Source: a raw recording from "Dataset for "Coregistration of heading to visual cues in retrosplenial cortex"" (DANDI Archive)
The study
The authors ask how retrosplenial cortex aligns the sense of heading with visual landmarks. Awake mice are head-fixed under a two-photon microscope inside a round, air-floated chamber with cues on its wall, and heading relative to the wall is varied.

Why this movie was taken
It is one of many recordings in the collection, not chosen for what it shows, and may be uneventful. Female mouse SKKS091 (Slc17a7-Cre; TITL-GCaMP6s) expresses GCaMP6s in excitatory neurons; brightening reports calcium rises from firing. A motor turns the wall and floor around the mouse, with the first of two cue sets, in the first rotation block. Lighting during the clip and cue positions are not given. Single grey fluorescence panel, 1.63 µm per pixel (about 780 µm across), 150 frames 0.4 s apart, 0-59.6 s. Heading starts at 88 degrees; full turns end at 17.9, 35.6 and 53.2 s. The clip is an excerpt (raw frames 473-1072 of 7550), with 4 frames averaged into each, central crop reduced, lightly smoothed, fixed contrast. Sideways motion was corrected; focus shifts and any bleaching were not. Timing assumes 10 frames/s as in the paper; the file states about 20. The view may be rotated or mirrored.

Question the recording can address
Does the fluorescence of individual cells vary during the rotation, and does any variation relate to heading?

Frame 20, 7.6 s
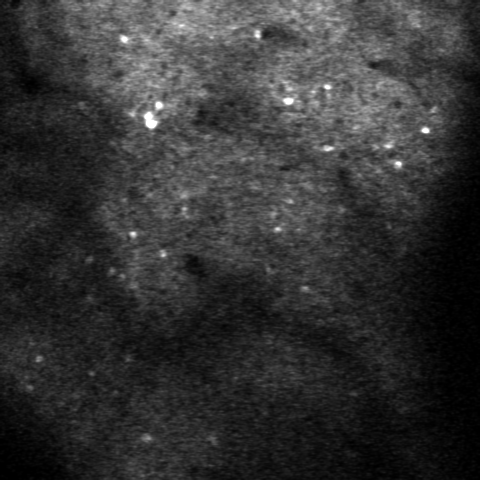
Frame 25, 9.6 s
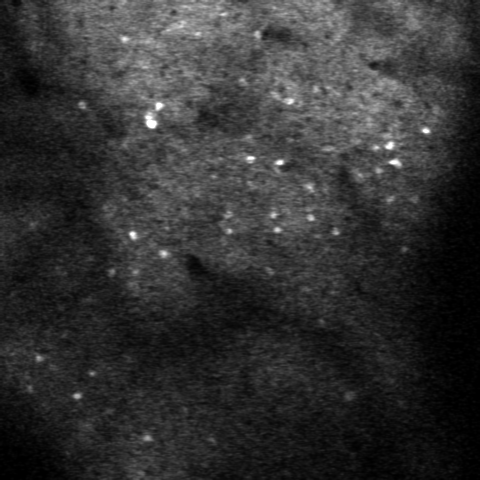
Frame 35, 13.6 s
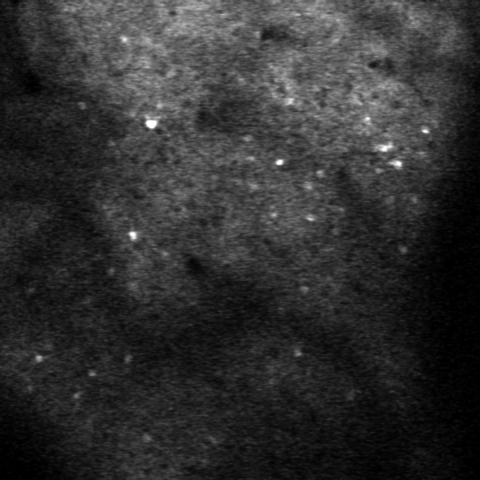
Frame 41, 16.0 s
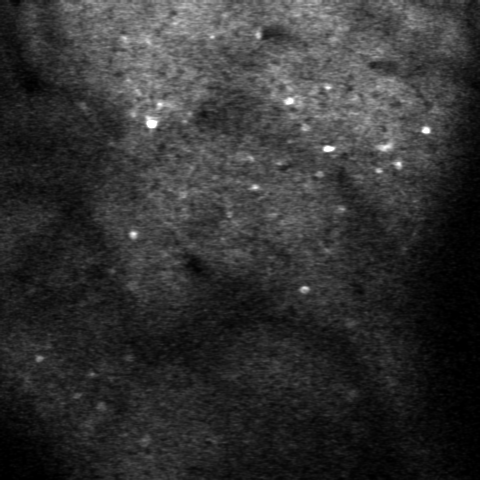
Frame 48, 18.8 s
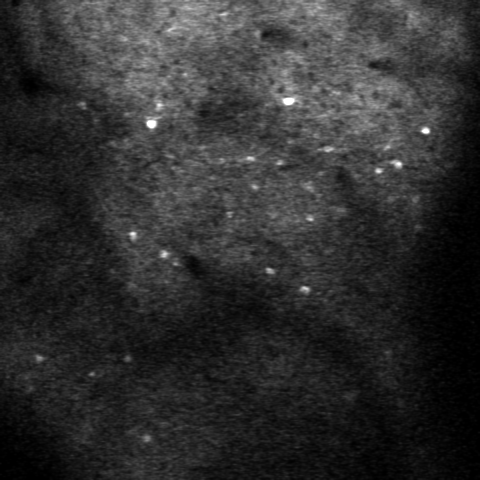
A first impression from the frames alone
Two separate cells seem to recur about every half turn, at nearly the same two headings. Seen: the upper-centre cell is bright near 6.8 s, weaker at 16.0-16.8 s, present at 24.8-25.2 s, strong at 33.2-37.2 s and strong at 42.8-44.0 s, so onsets are roughly 8.5-9.5 s apart against a half turn of about 8.9 s. The vessel-edge cell is visible near 7.6-8.4, 15.2, 35.6, 44.0, 52.4-57.6 and 59.6 s, with an earlier note placing a response in every turn. Both therefore favour roughly 7 s and 16 s into a turn. The notes treat these as one-turn repeats plus untidy extra activity. Inference: a two-lobed heading response, as described in some retrosplenial neurons in symmetric surroundings, or responses to two similar cues. Against: the upper-centre cell misses its expected bout near 51.5 s, and the vessel-edge bouts vary in length.

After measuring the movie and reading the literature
Two brain cells brighten about every half turn
While a patterned wall turned around a mouse, two retrosplenial neurons lit up in bouts mostly half a turn apart, but they were picked by eye from 218 spots, one minute of film cannot show that they are true two-direction cells, and no such group separate from a four-times-per-turn rhythm was shown.

What counts against the claim comes first. The two cells were chosen by eye and rank only about 21st and 15th of 218 ROIs for half-turn reliability; about 1% of random ROI pairs do as well. The vessel-edge cell has a low flip score. The upper-centre cell is silent through the end of the third turn. Across the population, two-cycle reliability largely disappears once the four-cycle component is removed (15 to 6 of 218 ROIs, p 0.07). Four other rotating movies show no excess. Cue layout, darkness, a changed speed, running and the full recording could not be tested.

What is seen: 2 of 2 named cells do show repeated calcium bouts, mostly half a turn apart. The upper-centre cell starts at 6.4, 15.6, 24.8, 32.8 and 42.8 s and the vessel-edge cell at 7.6, 14.8, 25.2, 34.4, 43.6 and 52.0 s, against a half turn of about 8.9 s. Peaks fall near 60 and 245 degrees. Shifting each half turn independently gives p of about 0.02 and 0.01, or 0.008 jointly, uncorrected for selection. Consecutive half turns are as alike as full turns, so this is not simply once-per-turn tuning. Focus, image shift, vessel darkness and global brightness do not explain it.

The population result is firmer and different from the finding. In this movie 22, 15, 2 and 32 of 218 ROIs exceed a null that preserves cell-to-cell correlation at one, two, three and four cycles per turn, with about 2 expected; the two- and four-cycle counts survive neuropil and global regression. Off-tissue and vessel patches lack the rhythm, so a light leak is unlikely. Injected two-lobed signals of 2-3 SD were mostly recovered in the other rotating movies, weak ones of 1 SD were not.

The cause is inferred and untested. The session is labelled Remapping, for which Methods describe four different quadrants; borders would give four events per turn, and features shared by opposite quadrants two. Running or arousal locked to the wall remains open.

The source paper reports bimodal landmark and alignment cells 180 degrees apart in a chamber with symmetric cues, and rat retrosplenial cells show two- and four-fold tuning in symmetric compartments. What is left as new is only the setting. Averaging and smoothing should not create this timing, but a 3.3-turn excerpt can easily contain a lucky run. I judge the bouts real, a genuine two-lobed component in both cells about as likely as not, and stable two-direction cells unproven.

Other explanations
1. Chance selection of two cells from 218 with slow irregular bouts. For: uncorrected p 0.01-0.02, ranks 21 and 15, about 1% of random pairs as good, VE flip score 0.13. Against: integer-only population excess, and similar headings in the two cells. About 0.35.
2. Partial expression of a four-lobed cue-border response. For: 9 of 14 two-fold ROIs are also four-fold, and the two-fold excess mostly goes when four-fold is removed. Against, for these two cells: four-fold p 0.20 and 0.68. About 0.1 for these cells, likelier for the population.
3. Once-per-turn tuning plus extra activity. For: 1-fold tuning in 22 of 218 ROIs. Against: consecutive half turns are as alike as full turns (0.35 v 0.25; 0.35 v 0.26). About 0.1.
4. Running, arousal or mechanical wobble locked to the chamber. For: two-fold phases cluster at 74-142 deg modulo 180 (R 0.78). Against: the two-fold count survives global and neuropil regression (16 of 218). Running not available; untested. May contribute.
5. Optical artefact. Off-tissue and vessel patches show 2- and 4-fold power of at most 0.008; four-fold phases are spread (R 0.21); focus, shift and vessel correlations are low. Under 0.05.

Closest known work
Nearest: PMC10082791 (source; opened): same lab, preparation and area; bimodal cells 180 deg apart, with symmetric paired cues and light-on/off controls. Left as new: only the setting, a chamber inferred to have four different quadrants.
PMC9761682 (opened in passages): rat retrosplenial two- and four-fold directional cells in 2- and 4-compartment environments; freely moving.
PMC11399390 (opened in passages): four-fold symmetry in rat retrosplenial egocentric cells in a square box, bidirectional postrhinal HD cells with two identical cards; different geometry and method.
PMC6124005 (opened in passages): rat retrosplenial and postsubicular HD cells with two opposing cards of varying discriminability, tested for bipolar tuning; freely moving.
PMC6055052, PMC8496825 (abstracts only): models of bidirectional and landmark coding.
PMC7064342 (abstract only): two-photon landmark coding in mouse retrosplenial cortex in virtual reality.

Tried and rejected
A circular-shift null on the whole trace, as the first reader proposed, keeps two-cycle power when heading advances steadily; replaced by independent shifts of each half turn.
Raw power spectra are 1/f-dominated and did not separate this movie at 2 cycles per turn.
Matching this field to the other SKKS091 movies failed.
Could processing have made it? Four-frame averaging at 0.4 s and 0.7 px smoothing act alike at all headings and are fast beside 8.9 s bouts (inference). The contrast ceiling clips the brightest pixels, which can flatten peaks but not time them (inference). It is single-plane imaging, not a projection. Rigid registration leaves focus shifts, checked in a check. The real risk is the excerpt: 60 s, about 3.3 turns and six whole half turns of a 7550-frame recording, so a run of regular bouts could be a lucky stretch. The 10 v 20 frames/s doubt changes seconds; I took the supplied heading to be matched to frames.

